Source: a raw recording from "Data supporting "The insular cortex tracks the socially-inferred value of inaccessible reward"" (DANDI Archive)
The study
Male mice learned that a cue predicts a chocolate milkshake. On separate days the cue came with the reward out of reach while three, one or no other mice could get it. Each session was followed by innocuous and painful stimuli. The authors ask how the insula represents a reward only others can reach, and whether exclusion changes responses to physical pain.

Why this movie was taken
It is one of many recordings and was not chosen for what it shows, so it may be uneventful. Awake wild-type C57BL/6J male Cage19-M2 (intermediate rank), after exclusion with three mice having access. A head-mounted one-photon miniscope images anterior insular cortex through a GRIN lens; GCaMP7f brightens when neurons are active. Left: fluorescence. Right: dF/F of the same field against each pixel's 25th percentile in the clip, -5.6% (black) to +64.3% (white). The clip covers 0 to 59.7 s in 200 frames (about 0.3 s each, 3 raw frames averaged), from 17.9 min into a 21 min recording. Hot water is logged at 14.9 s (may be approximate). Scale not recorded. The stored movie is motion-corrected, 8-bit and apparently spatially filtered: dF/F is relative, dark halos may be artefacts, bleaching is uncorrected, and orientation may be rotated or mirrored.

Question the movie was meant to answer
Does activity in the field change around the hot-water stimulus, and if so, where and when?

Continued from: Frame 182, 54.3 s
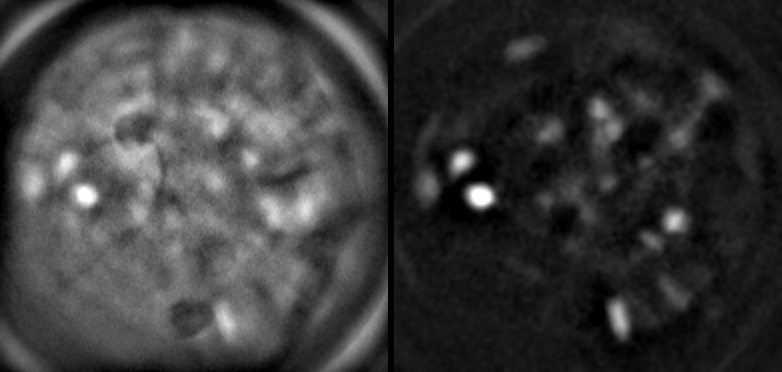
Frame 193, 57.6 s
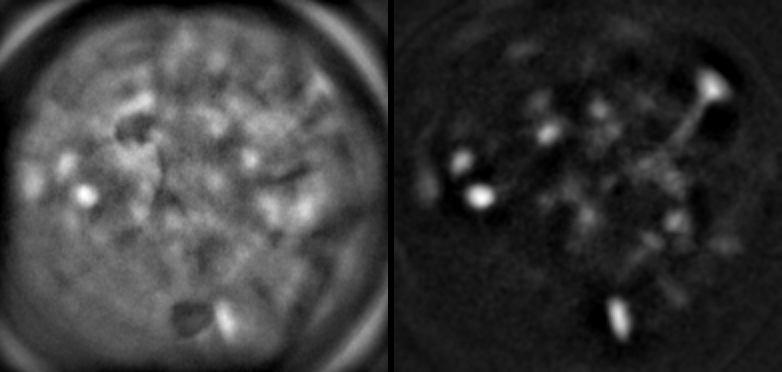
An insular neuron near the field's edge ramps up, about 39 to 43 s after the logged water. Its wedge-shaped soma climbs from about 19% dF/F at 54.3 s to 54% at 56.7 s, then begins to slip, while a long process becomes continuous toward mid-field. A raw rise at the soma and the smaller rise of the adjoining stretch of process favour repeated spiking with calcium entering a dendrite, perhaps in a pyramidal cell. This makes the edge signal I called less certain at 54.3 s more likely neuronal, although the adjoining dark area leaves some tissue shift possible. The process's far end was already active and does not rise with the soma, so another cell probably overlaps it.

By 57.6 s the process dims slightly as diffuse patches emerge beyond it, perhaps neighbouring cells or neuropil. A compact cell farther across brightens sharply after 57.0 s, suggesting a fresh burst. The far-side trio and the spot between the brightest raw cells fade, while the elongated cell beside the vascular spot stays strongly active. Turnover remains local, with no clear heat response.

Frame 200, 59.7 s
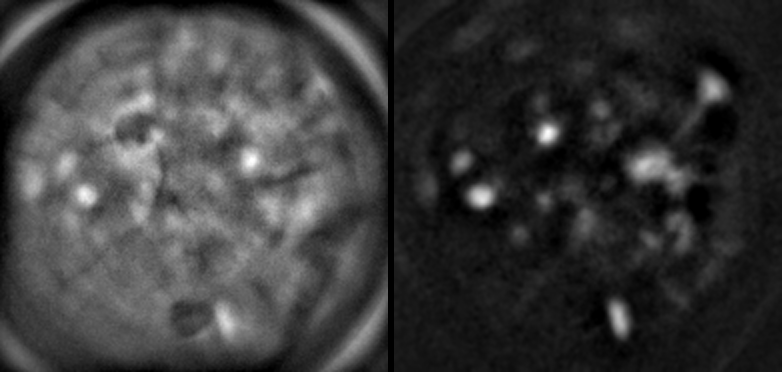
The insula ends the clip with one more local handover, 43 to 45 s after the logged water. The diffuse patch beyond the long process climbs steadily and is still rising at 59.7 s, while the wedge-shaped soma and its process fade. These opposite courses favour separate neurons over calcium spreading along one dendrite. A compact cell within the patch, at the place of the mid-field cell that resumed near 24 s, brightens in raw fluorescence too, so it is probably firing again, with the broader glow coming from neighbours, neurites or neuropil.

The compact cell that brightened after 57.0 s peaks near 58.8 to 59.1 s and slips, fitting a short burst. The far-side trio and elongated cell beside the vascular spot weaken. The spot between the brightest raw cells becomes curved beside a deepening dark area, where tissue shift is plausible.

Across the clip, small groups turn over both before and after the water. The one field-wide change is a lull: strongly active tissue halves between about 12 and 16.5 s and recovers by about 28 s. It spans the water but starts before it, so no clear heat-locked response is established, although this single trial cannot exclude a weak, sparse or suppressive one.

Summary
The insula combines bodily input with motivational state; skin temperature is mapped mainly in its posterior part (PMC9946826), so heat responses in this anterior field could be sparse. When neurons fire, calcium enters and brightens GCaMP7f, so each signal reports recent spiking. In this movie, activity passes among small, scattered groups of cells while most of the field stays near baseline, and some cells return: a member of the pair active at 0 s fires again near 8 s, the other from about 24 s. Before the logged water, compact cells fade, larger patches ramp up until about 4.8 to 6.6 s, and several cells join at 9.3 to 10.2 s. The strongly active share of the field (above 15% dF/F) then falls from about 5.6% at 12 s to 2 to 3% between 16.5 and 25.5 s, and recovers by about 28 s as separate cells start from 24 s onward. An adjoining mid-field pair is strong at 32.7 s, further groups join at 44 to 48 s, and several cells surge within about a second of 50.7 s. At 54 to 57 s an edge soma and part of an attached process brighten together, then fade as a neighbouring patch rises. Many signals last for seconds, suggesting repeated firing. What drives this turnover is unknown.

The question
Partly answered. Activity does change around the hot water, mainly as a lull rather than an activation: strongly active tissue halves and stays low for about 9 s. The decline begins about 2 to 3 s before the log, however, and lulls of similar depth occur in clips of two other mice some 7 to 15 s after innocuous pressure, so heat is not shown to cause it. No field-wide volley follows. Two local rises start within about half a second of the log, at about 15.3 s: a cell beside the dark, probably vascular spot, which peaks at 16.2 to 16.5 s, and an elongated edge patch that builds for several seconds. They are the best candidates for a sparse response, but onsets come at roughly two per second throughout the clip, so chance would produce such timing. The later clusters are too late for a direct response. The stored images show no abrupt displacement at the log. A single trial and an approximate log leave a weak, sparse or suppressive response open.

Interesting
1. The lull from about 16 to 25 s is the clip's one field-wide change, and it ends as separate cells start within a few frames of each other at 24.0 to 24.6 s. Falling arousal or stronger inhibition, then a brief shared input, could explain it. One of those cells had dropped below baseline by about 9 s, so its silence was not triggered by the water. Confidence is high for the lull and low for a heat link. Repeated, precisely timed warm and hot trials with movement, pupil and interneuron recording could test it.

2. The adjoining pair is equally bright at 32.7 s, but by 39.3 s one member is at about 58% dF/F and the other at 20%. The cells may share input but differ in excitability or inhibition. Confidence is high that they diverge, low about the mechanism. Source-separated traces, two-photon imaging and paired recordings could test it.

3. An edge soma and the near part of a long process brighten together from about 54 s, the soma peaking at 56.7 s, suggesting calcium entry into a dendrite during repeated firing. Confidence is moderate, because the far end was already active, another cell probably overlaps it, and tissue may shift. Sparse labelling with two-photon imaging and a calcium-insensitive reference could test it.

